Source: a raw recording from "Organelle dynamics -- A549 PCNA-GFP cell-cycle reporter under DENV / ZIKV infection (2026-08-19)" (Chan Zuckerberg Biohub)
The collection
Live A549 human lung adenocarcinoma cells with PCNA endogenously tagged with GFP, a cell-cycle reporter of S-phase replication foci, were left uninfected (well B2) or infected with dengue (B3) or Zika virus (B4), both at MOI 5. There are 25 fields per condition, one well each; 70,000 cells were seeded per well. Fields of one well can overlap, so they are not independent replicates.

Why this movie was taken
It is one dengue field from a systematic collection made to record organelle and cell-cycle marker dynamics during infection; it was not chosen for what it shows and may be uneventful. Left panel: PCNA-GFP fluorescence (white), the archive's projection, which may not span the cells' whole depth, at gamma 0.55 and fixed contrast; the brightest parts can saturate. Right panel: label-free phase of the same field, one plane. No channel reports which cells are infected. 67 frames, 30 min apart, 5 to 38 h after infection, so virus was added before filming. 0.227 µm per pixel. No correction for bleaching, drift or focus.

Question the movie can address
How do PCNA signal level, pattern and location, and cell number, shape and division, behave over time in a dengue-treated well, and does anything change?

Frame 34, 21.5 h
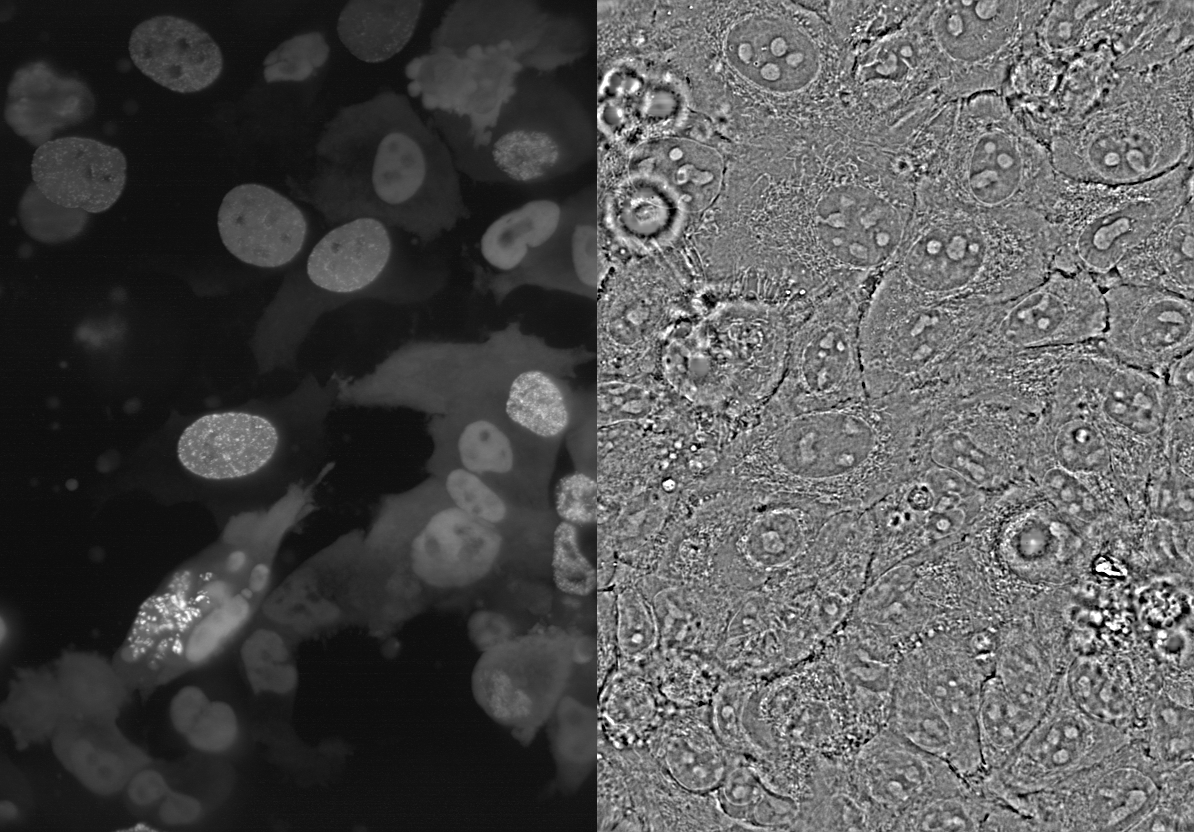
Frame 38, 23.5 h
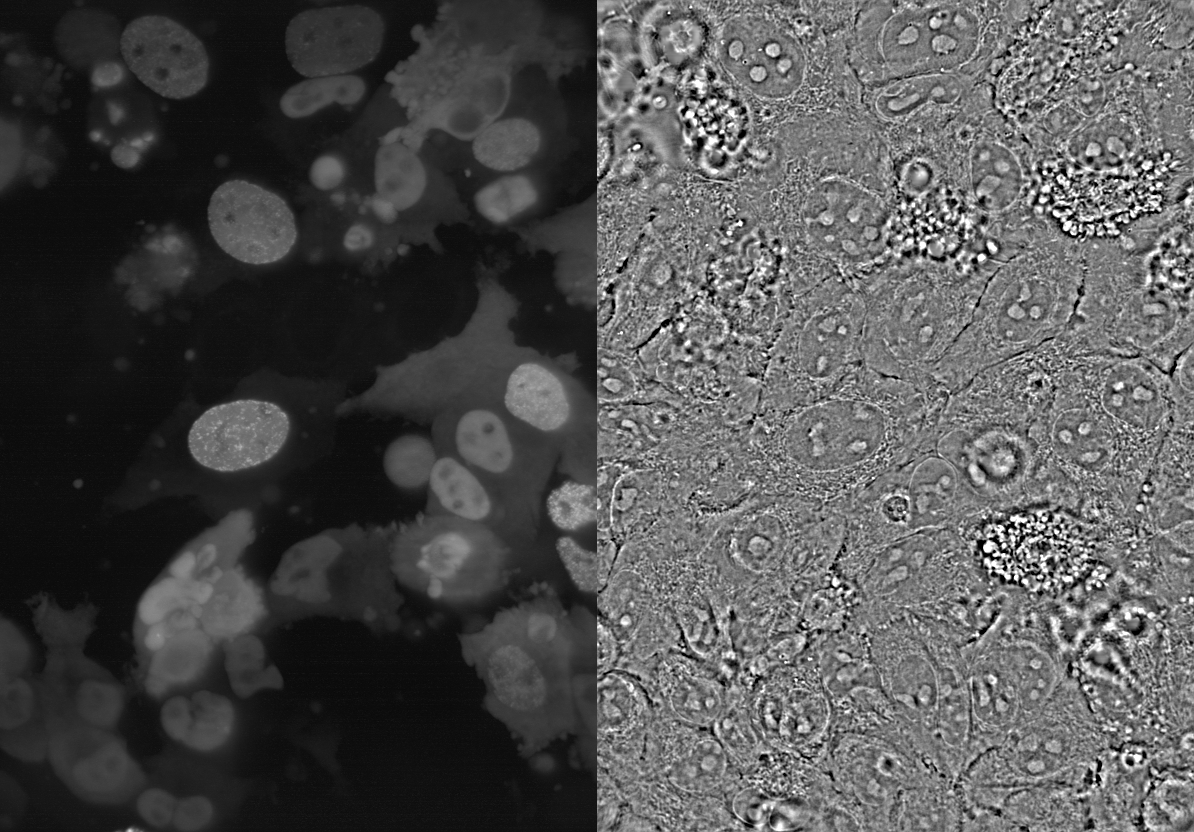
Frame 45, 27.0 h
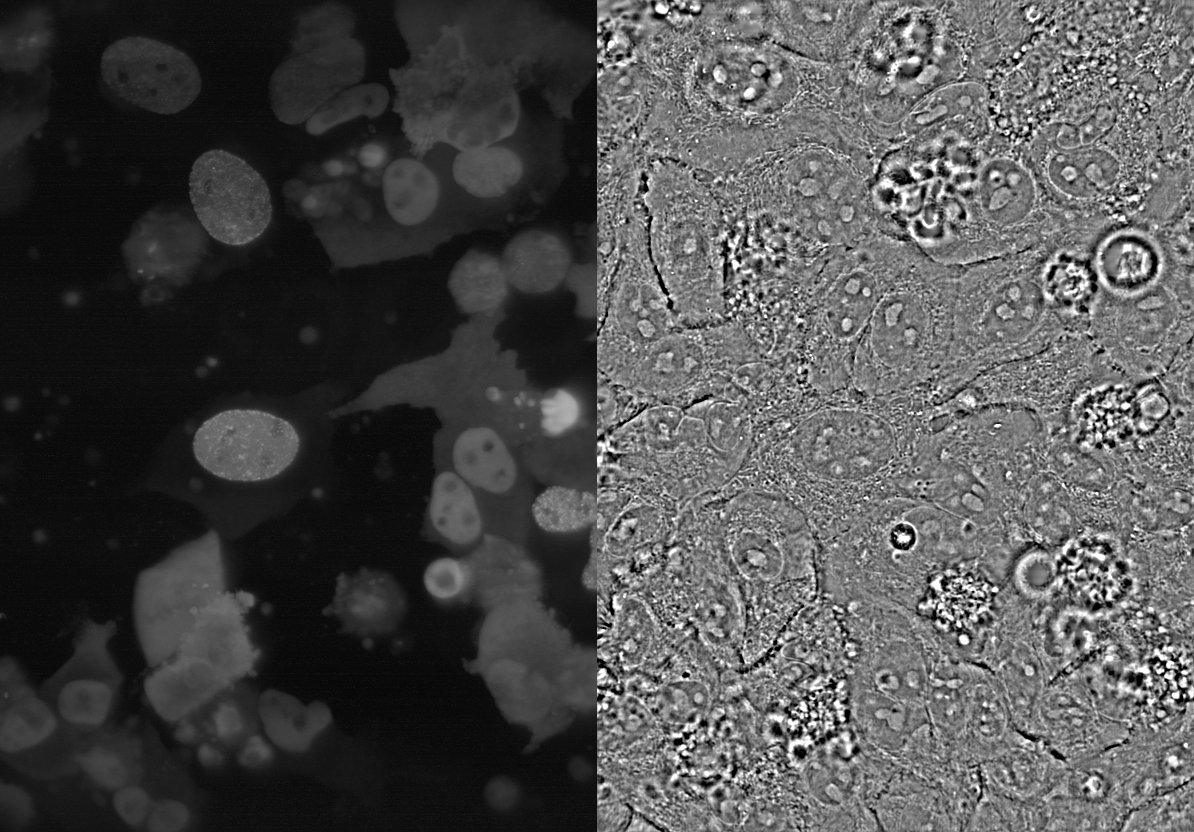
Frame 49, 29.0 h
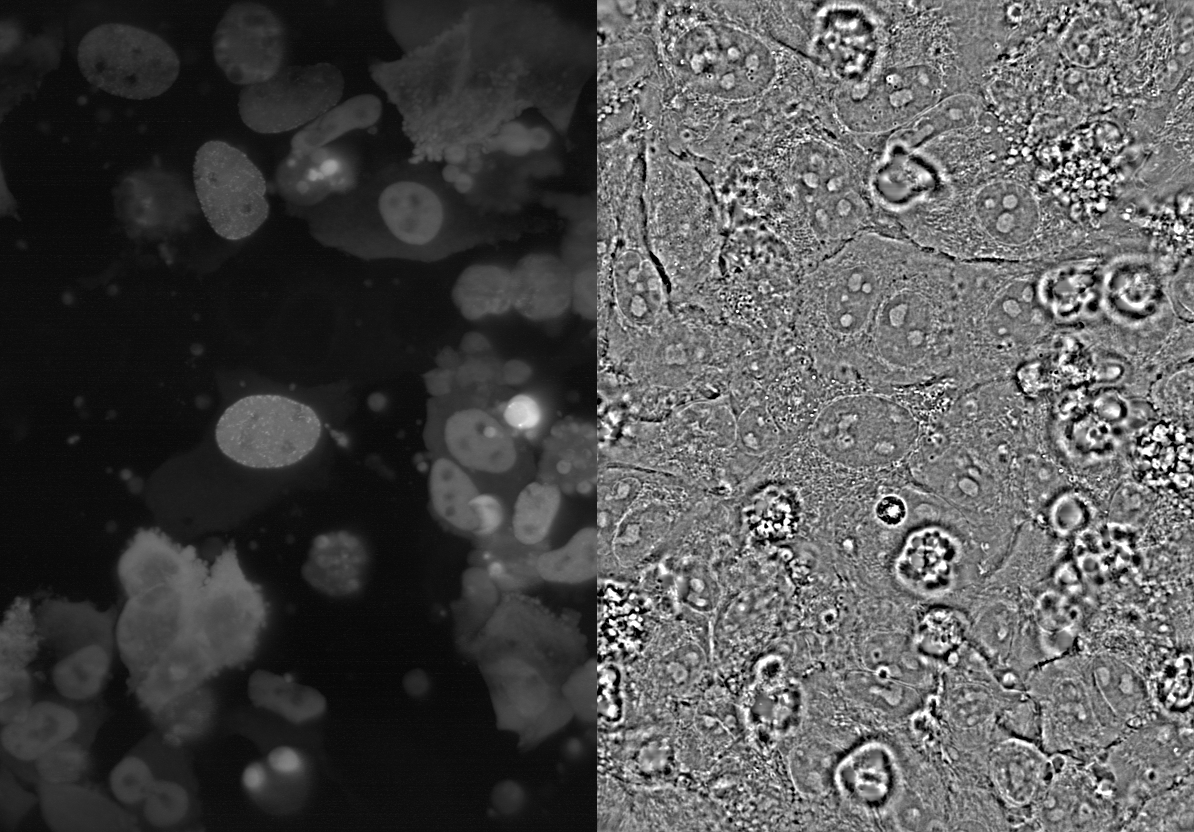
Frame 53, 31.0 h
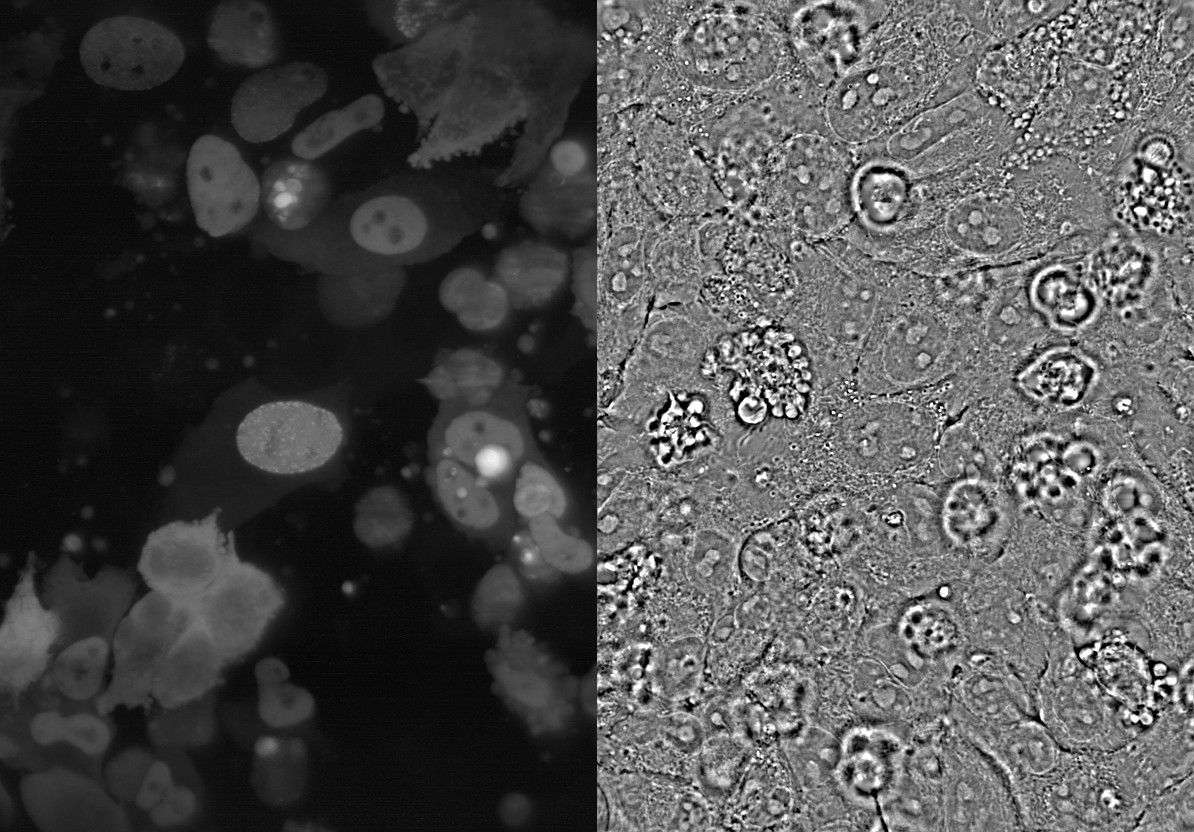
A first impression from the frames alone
Daughters of late divisions re-form nuclear outlines but keep PCNA in the cytoplasm for many hours. Seen: several dim nuclear compartments stand out against brighter cytoplasm and persist to the end, whereas the pair present at 5 h refilled within about 2 h and a lower-left pair born at 21 h refilled within 3.5 h. Established from other work: dengue lowers Nup153, Nup98 and Nup62 in Huh-7 cells by 24 h [PMC7354628]. Inference: import rebuilt after mitosis fails, making mitosis a step that exposes a defect hidden in interphase nuclei already full of PCNA. Parental lobed nuclei with abnormal envelopes and one failing daughter at 13 h are alternatives to a viral cause.

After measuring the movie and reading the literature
Some daughter nuclei stay dark in PCNA
In one dengue-treated field, daughters of 3 of 5 measured divisions had nuclei darker in PCNA than nearby cytoplasm for hours, but another division at the same hour refilled within about 2 hours and 1 of 6 measured uninfected divisions was slow too, so an effect of the virus is not shown.

Missing first: nothing here marks infection, DNA, nuclear pores or general import. Cause and mechanism are untested.

PCNA spreads through the cell at mitosis and must return to each daughter nucleus. In the main dengue field I measured five divisions. In three, at about 21, 23 and 28 h, daughters contained nuclear areas darker than nearby cytoplasm. One stayed so to the film end, 15 h after division. One could be followed for only about 6.5 h. In the last division, the upper daughter's late values were 0.68-0.81 or 0.93-1.05 depending on the reference disc, while the lower daughter stayed mostly at 0.30-0.69 with doubtful references. Phase shows outlined compartments with nucleoli at dark areas, so at least the clearest are nuclear.

The other two divisions refilled. One lies in the same frame as the failing 21 h division and reached twice the cytoplasmic level by 2 h; an interphase neighbour stayed nuclear to the end. Time since virus addition alone does not explain failure, although the refilling cells may be uninfected.

Controls weaken a virus-specific claim. Five of six measured uninfected divisions refilled promptly, but the sixth, at 33 h, was slow. One of its daughters reads 0.48-0.61 throughout its 5 h against bright cytoplasm, overlapping the dengue values, and near 1 on average against another reference. The Zika division measured was slow and then recovered. Of two other dengue fields, neither gave a clear repeat: in B3_0014 two divisions refill and one is doubtful, and B3_0128 recovers by eye.

Could the projection make this? Thick or touching cytoplasm can deepen the contrast, and several references lie there, so I do not rely on the depth of the ratios. It does not readily make sharp, moving compartments matching phase outlines, but overlapping GFP-negative nuclei could add some.

My leading account, at about 0.4, is fragmented, micronucleus-like nuclei that accumulate PCNA poorly. Three of four dark daughters show several compartments. Against it, one failing mother was not clearly lobed, and a multilobed uninfected daughter refilled at once. Ordinary slow recovery is next, then dengue pore damage.

The nearest opened papers are PMC7354628, on nucleoporin loss in dengue, and PMC5814256, on micronuclei lacking import machinery. My searches found no report of post-mitotic PCNA exclusion in dengue. What is new is a description in three divisions of one field, not an effect of dengue.

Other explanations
1. Slow tail of ordinary post-mitotic PCNA recovery, exaggerated by choice of reference cytoplasm (about 0.25). For: 1 of 6 measured uninfected divisions is slow, one daughter at 0.48-0.61 for 5 h by the brighter reference; Zika daughters are slow. Against: lower left 1 stays at 0.6-0.7 to +15 h, longer than any control could be followed after the slow division.
2. Dengue damage to nuclear pores exposed by mitosis (about 0.2). For: nucleoporin loss in dengue-infected Huh-7; the longest case is in dengue. Against: a simultaneous 21 h division and f29 in B3_0014 refill, though those cells may be uninfected; no clear repeat in 2 other dengue fields.
3. Overlap: thick or touching cytoplasm, or nuclei of GFP-negative cells under or over the sheet (about 0.08). For: many nuclei in phase carry no GFP. Against: sharp compartments move with the daughters.
4. Stress or approaching death (about 0.07). For: many cells die. Against: lower-left daughters stay spread to the end.

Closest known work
Nearest opened: PMC7354628 (passages read): dengue and Zika reduce nucleoporins in fixed Huh-7 cells. Same: a possible route to poor import. Differs: no PCNA and no division history in the passages read. PMC5814256 (passages read): most micronuclei in HeLa and U2OS lack importin beta and FG nucleoporins. Same: enclosed chromatin poorly equipped for import. Differs: no virus and no hours-long PCNA tracking in the passages read. Left as new: only a live description of hours-long PCNA-dark daughter compartments in a dengue-treated well, without a tested cause. Abstracts only: PMC5180086, PMC11379398, PMC7289584.

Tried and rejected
Bleaching, saturation and repeated frames as causes. Well-wide import failure after about 20 h (21 h lower-left division and B3_0014 f29 refill). Absence in uninfected cells (B2_0006 f57 is slow). Lobed mothers as a sufficient account (lower left 1; B2_0127 f36 upper). B3_0014 f22 as a clean replicate (no clear nucleus). A third uninfected field could not be opened. My earlier draft left out the 0.48-0.61 uninfected values and wrongly called the lower-left mothers collectively lobed; both are corrected here.

